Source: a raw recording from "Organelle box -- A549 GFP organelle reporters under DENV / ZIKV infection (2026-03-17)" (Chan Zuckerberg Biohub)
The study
Live A549 human lung adenocarcinoma cells, each well carrying one GFP-tagged organelle marker, are imaged in 3D every 6 hours on a spinning-disk confocal, uninfected or after dengue or Zika virus was added.

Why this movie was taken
It is one of nine dengue fields (well C2) filmed with this marker, alongside nine Zika fields (well D2) and two uninfected fields (well A2), as part of a systematic collection; it was not chosen for what it shows. Left: GFP-tagged H2BC21, a chromatin marker, as a maximum projection that may not span the cells' whole depth, reduced in size, at gamma 0.7 and fixed contrast; the brightest parts can saturate. Right: label-free phase of the same field, a single plane reconstructed from brightfield. Scale 0.353 µm per pixel. There are only five frames, at 0, 6, 12, 18 and 24 h after the first; filming began a few hours after virus was added, dose not given. No channel reports which cells are infected. Cells can move, divide or detach unseen between frames. Bleaching, drift and focus are uncorrected. Fields of one well may overlap and are not independent replicates.

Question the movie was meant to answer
What, if anything, changes in the chromatin signal, and in the number, shape and arrangement of the cells, over 24 h in a dengue-exposed well?

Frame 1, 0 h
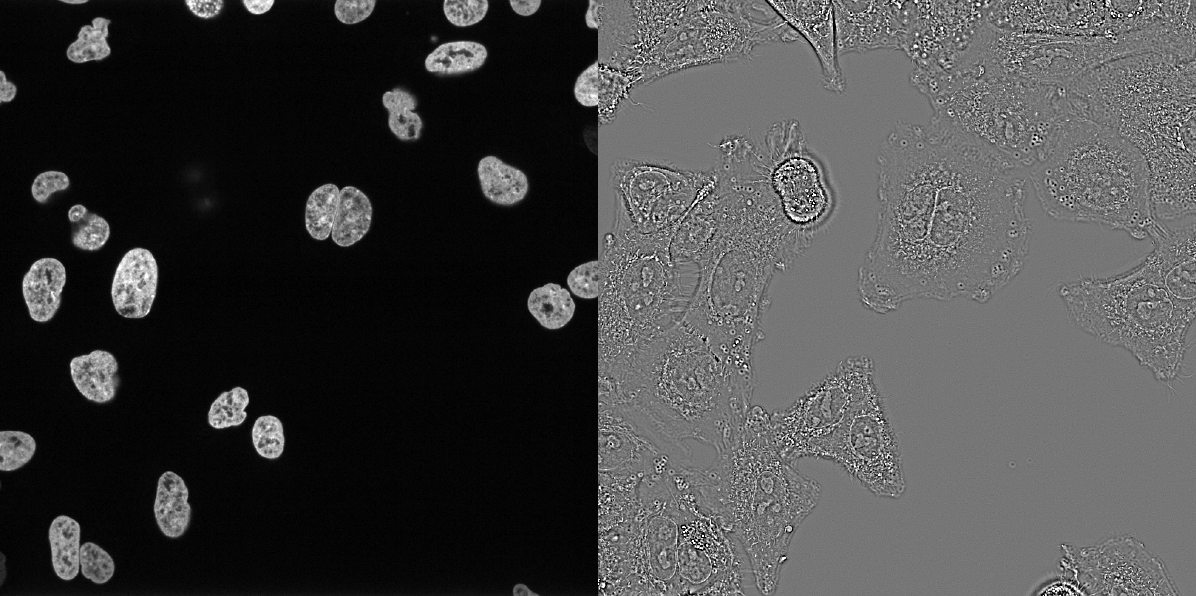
These A549 lung carcinoma cells carry GFP-tagged H2BC21, a core histone built into nucleosomes, so the signal shows how DNA is packed. Interphase chromatin fills each nucleus in a fine texture, denser at the rim and in small foci, and leaves dark gaps that are mostly nucleoli. Dengue is an RNA virus that copies itself on remodelled ER membranes in the cytoplasm, so any chromatin effect would probably be indirect or come from viral proteins that enter the nucleus; in other work, its capsid protein binds histones. The experiment asks whether nuclei, division or survival change as infection proceeds.

Now, a few hours after exposure, the cells are mostly flat and adherent, forming a patchy layer with broad bare areas. One rounded, waisted cell is probably finishing division: two faint, blurred chromatin masses lie within it, likely dim because they sit above the imaged depth. A large spread cell holds two nuclei pressed together, suggesting an earlier failed cytokinesis, though fusion is possible. Several nuclei are lobed or kidney-shaped, and one has a small chromatin body beside it, probably a micronucleus. Such irregularities are common in this aneuploid cancer line, so they cannot be credited to dengue, and no signal identifies infected cells.

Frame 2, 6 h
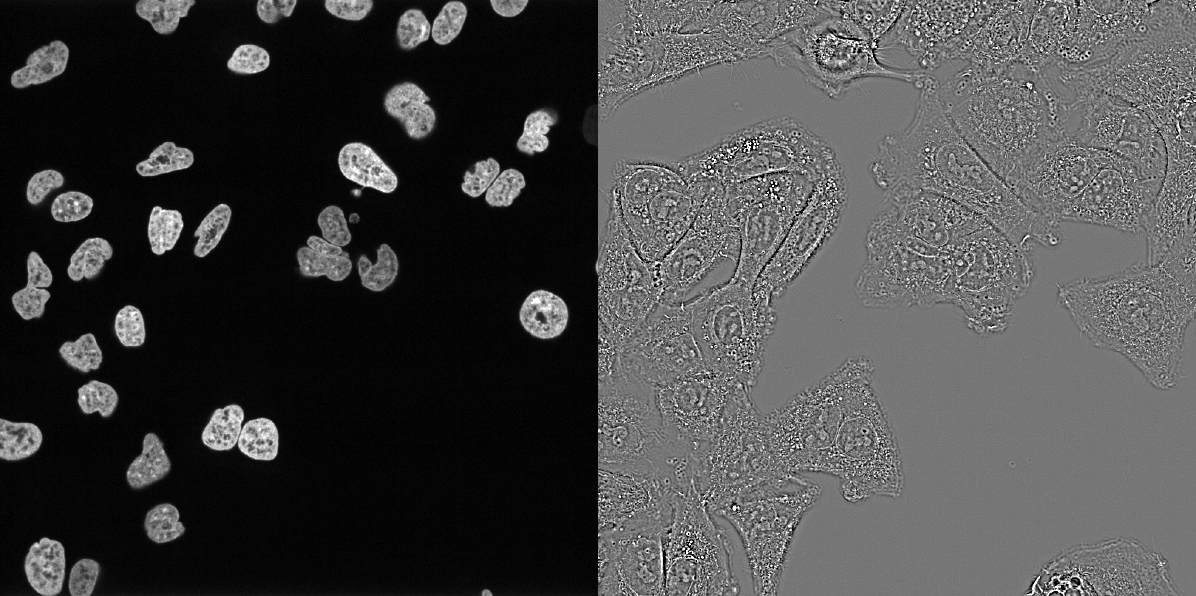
The population kept dividing over these 6 h: about a quarter more nuclei are in view, though migration across the field edges could add some. The rounded cell has flattened, and similar nuclei now lie beside its former site, consistent with completed division, although the daughters cannot be matched with certainty. A single nucleus among the cells farther right has given way to a close pair, probably sisters.

The most telling change is in the large binucleate cell. Its two nuclei have been replaced by about four dimmer, unequal ones, some lobed, one crescent-shaped, with a small chromatin body nearby. Their combined signal about equals that of the original two, so the same chromatin has probably been shared out among more nuclei. A likely route is one mitosis with extra centrosomes, pulling the doubled chromosome set toward more than two poles. The much brighter nucleus beside them, behind a clear cell border, is probably a neighbour that moved in. Such errors occur in uninfected A549 cells too.

The two nuclei in the small lower island have enlarged and gained about a third more signal, consistent with S-phase doubling of DNA and histone. Chromatin elsewhere keeps its interphase texture, without obvious widespread condensation or cell loss.

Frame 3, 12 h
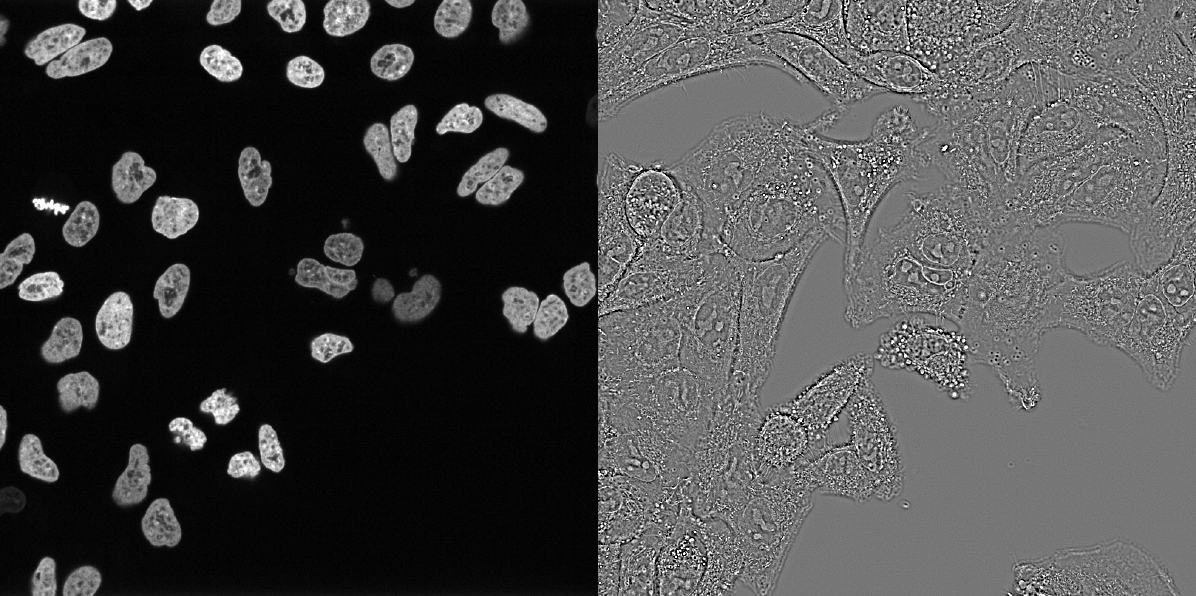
Proliferation dominates this interval: nuclei in view rise from the upper thirties to about 50, partly through inflow at the edges. In the lower island, the two large nuclei have given way to four smaller ones, as expected if both cells passed through G2 and divided. Three are ragged, one with a small chromatin body beside it, so they probably left mitosis recently and are still decondensing, though early damage cannot be excluded. The large round nucleus at the right is now a close pair, probably sisters. Near the left edge, a rounded cell holds a bright, compact plate, chromosomes aligned at metaphase, so cells are still entering mitosis.

The dim nuclei from the binucleate cell have moved into two groups: a packed cluster in a compact, granular cytoplasm, and a large curved nucleus with a small round one in a flatter, spread cytoplasm. A beaded border runs between them, so the faulty mitosis seems to have been followed by at least partial cleavage into two unequal, multinucleate parts. Several small chromatin bodies support missegregation. Below them, a compact, granular cell has appeared, perhaps a stressed or migrating arrival; its nucleus is not fragmented. Dengue has produced no obvious field-wide chromatin change or division block.

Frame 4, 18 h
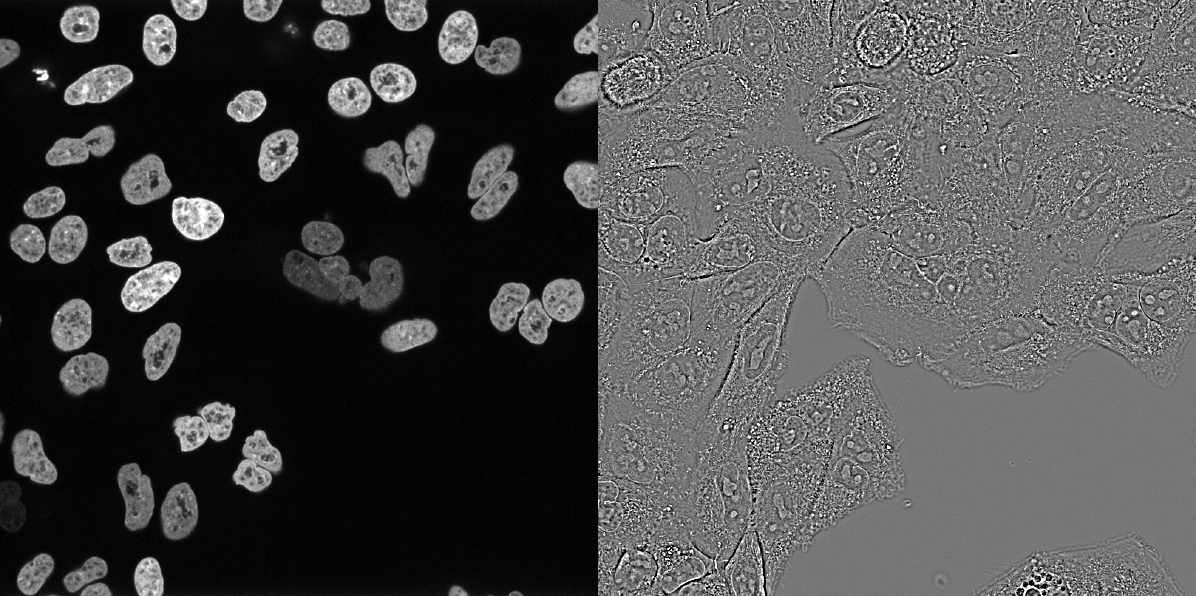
The cells are still dividing and spreading into bare space: the long gap in the upper layer and the gap at the right have filled, the small gap between them has shrunk to a slit, and nuclei in view rise to the mid- to upper fifties, partly through edge inflow. The metaphase plate is gone and two interphase nuclei near its site are plausible daughters. Higher up, another rounded cell holds compact, intensely labelled chromosomes; a second, near the top, shows only faint specks, probably mitotic chromatin above the imaged depth. Mitotic entry therefore continues. Two nuclei near the left-centre have gained roughly a quarter to a half more signal and look coarser, perhaps approaching mitosis, since histone and DNA double through S phase, though depth also affects brightness.

The two groups of dim nuclei have come back together: they now touch, without a border between them, in what looks like one broad cytoplasm. The parts may have stayed joined and rejoined as cytokinesis failed late, or fused anew; in other work, daughters of a multipolar lung-cancer mitosis re-fused during cytokinesis [PMC3071733]. The granular cell has apparently flattened into the layer, which argues against lethal stress. The four lower-island nuclei remain lobed with clear nucleolar gaps, so incomplete decondensation cannot fully account for their shape. No field-wide condensation or fragmentation suggests a strong dengue effect.

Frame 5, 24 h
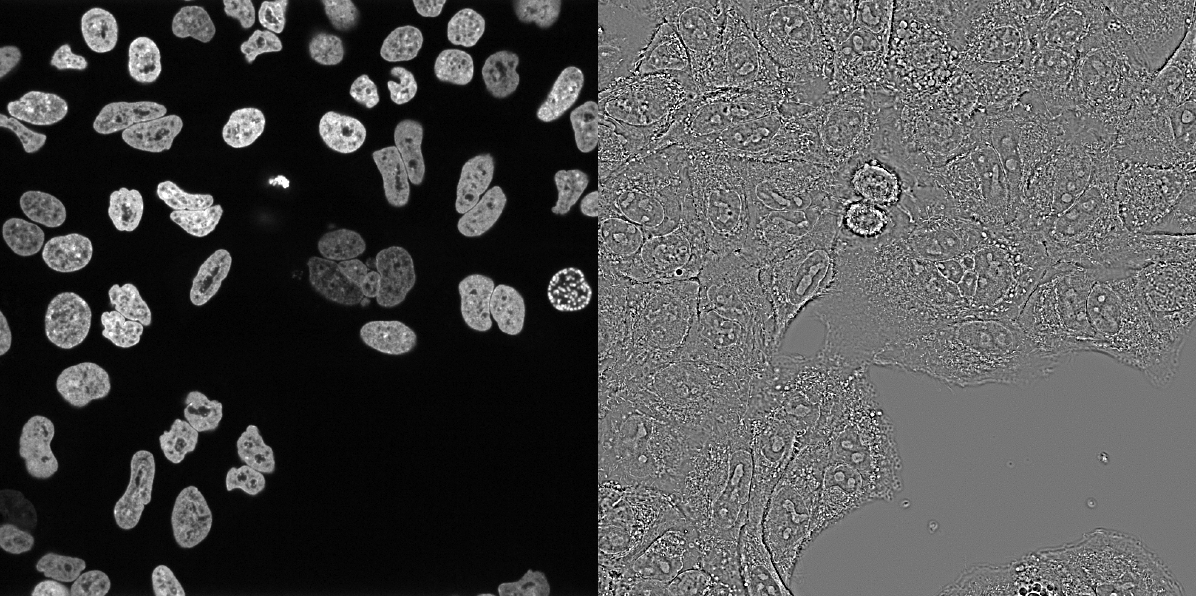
The population is still cycling: nuclei in view rise from the mid- to upper fifties to the mid-sixties, a little more than double the number at 0 h. One published A549 doubling time is 22.3 h [PMC1368995], so this is close to ordinary growth, with edge inflow and multinucleation adding to the count. Both cells rounded at 18 h are gone, and small interphase nuclei lie near their sites. The two bright, coarse nuclei at left-centre have given way to two close pairs, each with about the combined signal of its presumed parent, supporting the idea that they were approaching mitosis. One pair is deeply lobed, so irregular nuclei seem to arise repeatedly as daughters re-form them. Two touching rounded cells are probably late-mitotic sisters: one holds compact chromosomes and the other only a faint blur, probably because its chromatin lies outside the imaged depth. At the right, a round nucleus has condensed into many bright foci, most likely prophase, though abnormal condensation cannot be excluded.

The multinucleate cell survives, its dim, unequal nuclei unchanged in total area since 18 h. Its sheet has met the lower island, leaving a small enclosed gap. No field-wide arrest, chromatin collapse or death appears, but without an infection marker, this cannot show that infected cells are unaffected.

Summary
H2BC21 is built into nucleosomes, so its signal follows chromatin through growth, condensation, segregation and decondensation. Over 24 h these A549 cells kept cycling and spread into bare substrate, which shrank from nearly 40% of the field to about 20%. Nuclei in view rose from about 30 at 0 h to the mid-sixties at 24 h, a little more than double; edge inflow and multinucleation inflate the figure as a measure of division.

A rounded cell at 0 h had flattened by 6 h beside likely daughters. The two lower-island nuclei enlarged by 6 h and were replaced by four by 12 h. A metaphase plate at 12 h, rounded mitotic cells at 18 and 24 h and a probable prophase nucleus at 24 h show continued entry into mitosis.

One binucleate cell went wrong. By 6 h its chromatin had probably been shared among several dimmer nuclei; at 12 h these lay in two groups with a border between them, and by 18 h they touched in what looked like one cytoplasm. It survived to 24 h. Spreading nearly closed the upper gaps by 18 h and joined the sheet to the lower island by 24 h.

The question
The movie answers this partly. It clearly shows more cells, denser packing and continuing mitosis (12, 18 and 24 h). Most nuclei keep a granular interphase texture with dark nucleolar gaps throughout, average brightness barely changes, and no frame shows widespread condensation, fragmentation, rounding or detachment. Lobed nuclei and small chromatin bodies were already present at 0 h. Two uninfected fields filmed alongside also hold lobed nuclei and small chromatin bodies, and in the one that stayed measurable throughout, nuclei rose about as much (roughly 2.3-fold). Neither feature is therefore evidence of a viral effect.

Whether dengue changed anything is not answered. Infection is unmarked, filming missed the first hours, and a few fields from one well per condition cannot settle a rate. A few infected cells, a modest slowing of the cycle or a late effect would all be missed, as would deaths between frames if division replaced those cells.

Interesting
First, the binucleate cell (0 h) became a multinucleate one by way of an apparent partial split (12 h) and reunion (18 h). Its nuclei grew from about 460 to 810 µm² in total while their signal per area more than halved; other nuclei did not dim, so bleaching is unlikely, and a nearly fixed histone pool was probably spread through larger nuclei. Extra centrosomes could have produced a multipolar mitosis with late cytokinesis failure, and such daughters re-fuse in other lung-cancer cells [PMC3071733]. I am moderately confident of the outcome but less so of the route, because the division was unseen and fusion of separate cells is possible. Imaging every few minutes with centrosome and membrane markers would test it.

Second, two unusually bright, coarse nuclei at 18 h gave way to two close pairs by 24 h, each pair carrying about its presumed parent's signal. H2B content and early condensation may forecast division. This is suggestive, with only two cases and brightness affected by depth. Integrating signal through the full nuclear volume alongside a PCNA or FUCCI reporter would test it.

Third, the lower-island daughters stayed lobed from 12 to 24 h, well beyond normal decondensation. Missegregation, faulty envelope reassembly or a weak lamina could explain this. In other work, heavily dengue-infected A549 cells at 28 h had less lamin B1 and less of the cytokinesis proteins anillin and RACGAP1 in cytoplasmic extracts [PMC3966871], so a viral contribution is conceivable, but lobed nuclei are common without virus. I am fairly sure of the persistence but not the cause. Lineage tracking with lamin staining and chromosome counts, in infected and uninfected wells, would separate these and show whether dengue contributes.

